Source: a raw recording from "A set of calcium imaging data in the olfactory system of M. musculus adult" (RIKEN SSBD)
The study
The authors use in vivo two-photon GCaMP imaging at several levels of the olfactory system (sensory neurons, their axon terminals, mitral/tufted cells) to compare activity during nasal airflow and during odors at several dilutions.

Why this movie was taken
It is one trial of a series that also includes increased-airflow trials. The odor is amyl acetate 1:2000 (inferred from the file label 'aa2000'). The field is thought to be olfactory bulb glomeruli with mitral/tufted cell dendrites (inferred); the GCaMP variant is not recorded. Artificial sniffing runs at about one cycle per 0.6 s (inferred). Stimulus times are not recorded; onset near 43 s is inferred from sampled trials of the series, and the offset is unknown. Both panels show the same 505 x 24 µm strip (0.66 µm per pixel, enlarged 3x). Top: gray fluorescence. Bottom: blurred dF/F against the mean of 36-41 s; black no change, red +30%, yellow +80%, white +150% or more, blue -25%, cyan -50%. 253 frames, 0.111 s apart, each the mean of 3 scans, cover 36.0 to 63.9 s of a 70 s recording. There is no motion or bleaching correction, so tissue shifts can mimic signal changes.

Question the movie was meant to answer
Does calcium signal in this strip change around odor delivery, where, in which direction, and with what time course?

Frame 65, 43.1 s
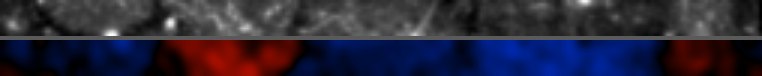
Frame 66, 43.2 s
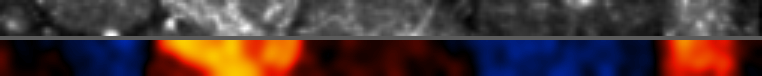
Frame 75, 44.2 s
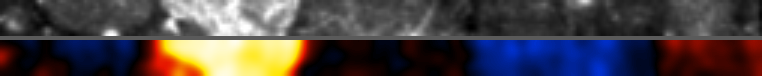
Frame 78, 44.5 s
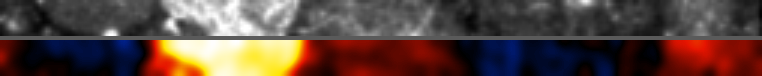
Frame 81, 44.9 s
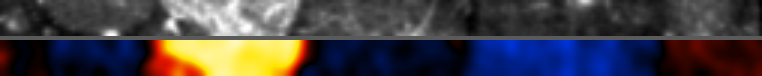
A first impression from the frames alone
Odor suppression keeps a fixed depth while both excited glomeruli adapt, and lifts before the neighbor's calcium has cleared. Frames and notes: the broad domain steps to about 8% below baseline (sniff-averaged) and stays near 8-9% low. Over the same time the neighbor falls from about 120% to 55%, and the far-end domain goes from nearly 60% to almost nothing. At 55.3 s the broad domain is already slightly above baseline while the neighbor is still about 23% up. Inference: inhibition driven in proportion to these two glomeruli should weaken with them. A constant depth fits better with reduced sensory input while odor is present, for example receptor antagonism or loss of airflow drive, or with inhibition from unseen glomeruli or a saturated inhibitory circuit. Calcium is an imperfect proxy for output, and the early release could simply mean the neighbor's spiking had already stopped.

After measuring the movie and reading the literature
Odor dims one bulb region by steady amount
In one 12-second odor trial, one part of a mouse's olfactory bulb stayed dimmed by a nearly constant amount, and its sniff-by-sniff signal shrank by about 30%, while a strongly activated region nearby lost about half of its response; ordinary saturating inhibition explains this as well as a fixed odor effect does, and the cause was not tested.

This rests on one odor trial, with no repeat, no other dilution, no sensory-input recording and no blocker. What follows describes that trial; the cause is untested.

Dendritic signals in this bulb follow each sniff even before odor. When amyl acetate arrives near 43.1 s, the neighbor more than doubles its resting signal and the far-end domain flashes and fades. The broad domain does the opposite. Its mean sits at -8.4, -8.5 and -8.6% in the three thirds of the odor, and the gray panel gives the same flat course. Meanwhile the neighbor falls from 113 to 50%. The broad domain's sniff modulation drops about 30% and returns afterwards, in five of five sub-columns. The middle domain's modulation barely changes, so the air pump has not simply weakened.

Several results narrow the claim. Only one of the two suppressed domains is flat; the rounded glomerulus tends to deepen, as does one of the broad domain's five sub-columns. The broad domain sagged about 3% before odor, so the step is nearer 5%. If a quarter of the middle domain's fading signal leaked into it, the true suppression would be weakening, although the dark stripe between them shows no such leak. And the release is not early: the neighbor's remaining signal is a 0.43 s tail, and its inferred drive ends in the same sniff in which the broad domain recovers.

Does a flat depth rule out inhibition by the excited glomeruli? It disfavors inhibition proportional to the neighbor's mean calcium: the predicted weakening would have been visible, and the same measure finds a decline in this domain in the airflow trial. But inhibition that saturates fits as well as an on-off odor step (18 odor sniffs). The neighbor's sniff-locked drive even grows while its mean falls. The original inference toward sensory suppression is thus allowed, not favored.

In the airflow trial the broad domain is excited together with the neighbor. Neighbor activity does not guarantee suppression, but airflow drives the broad domain directly, so this does not decide.

Suppressed glomeruli are well known. PMC8059884, the nearest paper opened, finds suppressed calcium mostly matched by reduced glutamate; PMC8578712 finds suppression surviving GABA-B block; PMC11908152 finds it growing sigmoidally with excitation. What remains new is a single within-trial comparison. The likely source paper could not be opened.

Imaging this domain's sensory terminals across dilutions, with glomerular inhibition blocked, would decide.

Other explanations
1. Reduced sensory drive in this domain (odor inhibiting its receptor neurons or their airflow response), about 25%. For: a step fits, sniff amplitude falls, the domain is airflow-driven, PMC8059884. Against: nothing in this movie favors it over saturating inhibition; PMC8578712 argues against a GABA-B presynaptic source, though not against receptor inhibition.
2. Suppression that really weakens but is levelled by a decaying haze or by drift, about 12%. For: leak of a quarter of the middle-domain signal is enough; drift is real. Against: the dark stripe next to the broad domain shows no positive transient, and sniff amplitude is flat in all thirds.
3. Inhibition linear in the neighbor's calcium, about 7%. Against: slope and sniff-mean BIC. For: steep pre-odor drift would allow it, though the post-odor return contradicts that line.
4. Inhibition by the neighbor's sniff-locked drive, included in the main explanation: that deconvolved modulation rises 0.50 to about 0.9 while the mean drive falls 39%, so the premise that the driver weakens holds only for the mean.
5. Focus change, bleaching or weaker nasal flow, together about 6%. Against: sharp reversible steps in one domain, middle-domain sniff amplitude nearly unchanged, in-plane shifts <=0.4 display px. Z motion untestable.

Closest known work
Nearest: PMC8059884 (opened passages). Same: M/T suppression and adapting excitation over repeated inhalations, glutamate and calcium together. Differs: 2-4 s odors, and the passages read do not test suppression depth against a neighbor's adaptation.
PMC8578712 (opened passages): M/T tuft suppression persists under GABA-B block, lost with APV+NBQX. Same phenomenon, with the pharmacology lacking here.
PMC11908152 (opened passages): suppression correlates with excitation across concentrations, sigmoidal. Differs: across concentrations, not within a trial.
PMC7335155 (opened passages): sensory-neuron antagonism in mixtures; mentions inhibitory responses in glomeruli.
PMC6367436 (opened passages): sparse lateral inhibition. PMC6597857 (opened passages): detecting suppression depends on ongoing activity. PMC4219419 (opened, search terms not found). PMC4585128 (search result only): habituation after 30 s odor.
Left as new: only a within-trial, 12 s comparison of a flat suppression with an adapting neighbor, in one trial, fitted equally by known saturating inhibition.

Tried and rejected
Early release as mechanistic evidence: rejected (indicator tail 0.43 s, same sniff). Step as uniquely best model: rejected, saturating neighbor models tie. Constancy as a general rule: rejected; the rounded glomerulus deepens in color (-0.0016/s, CI -0.0032 to -0.0001), not significantly in gray (-0.0028/s, CI -0.0061 to +0.0005).
Processing as cause: 3-scan averaging (0.111 s) resolves the 0.6 s sniff; the 4 um color blur cannot carry the neighbor's signal about 120 um to the broad domain, and the gray panel (lightly smoothed, not in dF/F color) gives the same result. The undisclosed detector offset changes percentages, not the flatness or the 30% ratio. The 28 s excerpt with a drifting 5 s baseline does affect absolute depth and leaves drift uncertain. A single 24 um strip hides other glomeruli.
Also: no duplicate frames, in-plane shift <=0.4 px; about 0.2% saturated neighbor pixels in one frame; within-odor correlation broad-neighbor r=0.22, far r=0.10; far coefficient -0.059, CI -0.144 to +0.024. First color scale fitted poorly, replaced.

